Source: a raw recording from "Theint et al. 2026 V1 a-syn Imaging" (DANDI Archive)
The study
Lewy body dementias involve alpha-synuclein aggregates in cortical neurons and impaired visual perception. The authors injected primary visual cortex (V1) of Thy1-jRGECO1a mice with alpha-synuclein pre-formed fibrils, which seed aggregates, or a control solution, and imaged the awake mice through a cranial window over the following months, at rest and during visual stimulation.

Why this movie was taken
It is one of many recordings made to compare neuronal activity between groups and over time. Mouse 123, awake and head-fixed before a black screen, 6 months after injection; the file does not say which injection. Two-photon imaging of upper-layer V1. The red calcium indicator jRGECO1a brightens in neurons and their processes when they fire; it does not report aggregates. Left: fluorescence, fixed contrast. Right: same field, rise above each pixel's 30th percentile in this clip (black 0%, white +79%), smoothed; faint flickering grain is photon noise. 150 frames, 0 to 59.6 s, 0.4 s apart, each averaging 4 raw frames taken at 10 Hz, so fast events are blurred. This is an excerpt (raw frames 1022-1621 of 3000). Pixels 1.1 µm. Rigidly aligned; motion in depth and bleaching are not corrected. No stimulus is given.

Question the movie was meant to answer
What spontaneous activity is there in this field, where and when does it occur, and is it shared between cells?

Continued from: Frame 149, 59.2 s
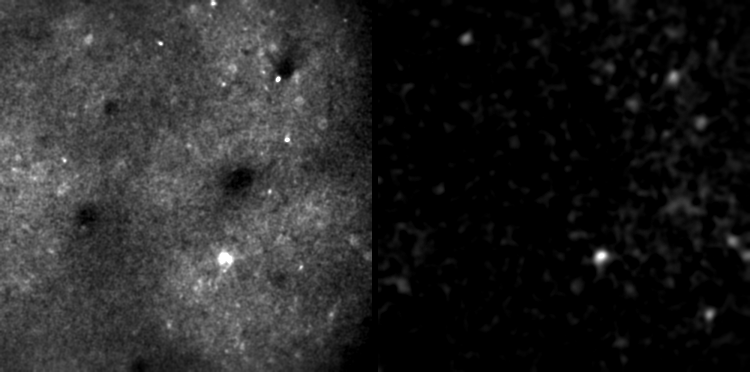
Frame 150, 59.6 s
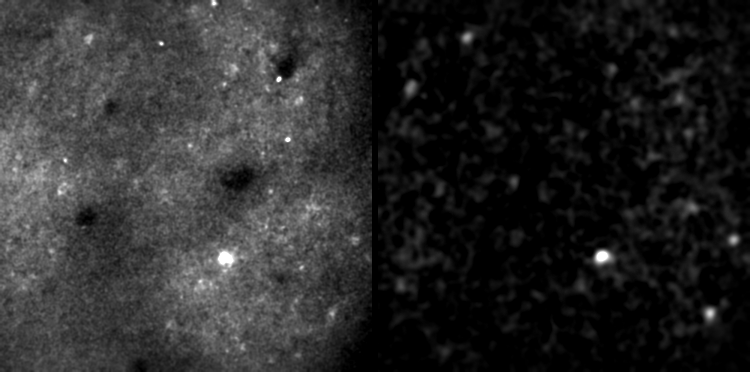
The network ends in sparse, non-uniform activity, with a few structures holding or gaining signal while others turn over. The brightest resting structure, below the central vessel, stays strongly raised. Having risen and fallen twice in the preceding seconds while the resting puncta stayed constant, it is most likely a neuron firing a further burst, so the indicator stored there hides a live cell. The structures near the upper left and lower right corners stay raised, the latter more strongly, consistent with continued spiking. Near the right edge one structure strengthens while its lower neighbour nearly vanishes, and the signals right of the upper vessel fade. A new one appears at the upper left, and neuropil there is only faintly raised.

Over the minute, firing was mostly brief and staggered, punctuated by scattered co-activations that drew on changing subsets and by a sustained rise in activity over the last twelve seconds. Shared drive is probable, and motion in depth explains little of it, but nothing here reveals the injection's effect.

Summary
Excitatory neurons in upper-layer V1 lie within dense neuropil, driven by thalamic, recurrent and perhaps arousal-related input. Spiking admits calcium, which brightens jRGECO1a until it is cleared. For the first 47 s, compact structures, many of them ring-shaped somata, fired in brief, staggered turns, about three at a time; over the whole clip roughly 80% of signals lasted 0.8 s or less. A few stayed raised longer or recurred, suggesting repeated spiking, such as the one left of the upper vessel at 12.8 to 13.2 and 27.2 to 28.0 s.

Scattered groups rose together at 10.0, 21.2, 37.2 to 38.0 and 44.0 s, and less clearly at 34.4 and 36.4 s. From 47.6 s activity roughly tripled: about twenty cells were active at 48.8 s, then, after a near-total silence at 52.0 s, about twelve at 53.6 s, declining by 59.6 s. Neuropil rose and fell across the whole field, by up to 13% above baseline, notably at 2.4, 10.0, 16.4, 26.0, 36.4, 41.2, 43.6 and 48.4 s. Near silence came at 15.2, 17.2, 18.8, 22.8 to 24.4, 42.0 to 43.2 and 52.0 s. Bright resting puncta stayed constant through these swings, so most are activity; slight movement is likely only around 47.6 to 50.8 s.

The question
The movie answers most of this. Spontaneous activity occurs in about a hundred scattered structures, and is sparse for most of the minute, then much denser from 47.6 s. It is partly shared: the number of simultaneously active cells varies almost four times more than if they fired independently, and more than twice as much even before 47.6 s. Co-active cells lie up to 300 to 400 µm apart and pair correlations are weak at every distance, which suggests a field-wide influence rather than one local cluster. Neuropil is strongly shared, brightening together in all quarters of the field, as in other V1 recordings [PMC5519560]. Membership changes: the groups around 37.6, 48.8 and 53.2 s share only a minority of cells. Common input is inferred, 0.4 s averaging cannot show synchrony, and another mouse in this dataset shows similar co-activation. One animal of unknown injection cannot reveal any effect of alpha-synuclein.

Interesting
First, neuropil and cells are only moderately coupled: neuropil rose about 11 to 12% at both 26.0 and 48.8 s, with about seven and twenty active cells. Incoming axonal or dendritic activity may not always make local cells spike. Confidence is moderate. Imaging axons and somata in separate colours, with pupil and running records, would test this.

Second, the network changes state at 47.6 s, and this period is interrupted by a silence at 52.0 s in which neuropil falls about 13% below baseline while the puncta keep their brightness. Arousal, inhibition, adaptation or withdrawal of drive could contribute; running alone drives excitatory V1 cells little in darkness [PMC5030095]. Confidence in the silence is good, in its cause low. Interneuron and behavioural recordings could separate these.

Third, the brightest resting structure stays silent until late, then fires around 54.4, 56.0 to 56.8 and 59.2 to 59.6 s, with the signal centred beside the resting spot. It is probably a rarely active neuron containing or touching stored indicator. Confidence is moderate. A z-stack, targeted electrical recording and later lysosomal and alpha-synuclein staining would identify it.

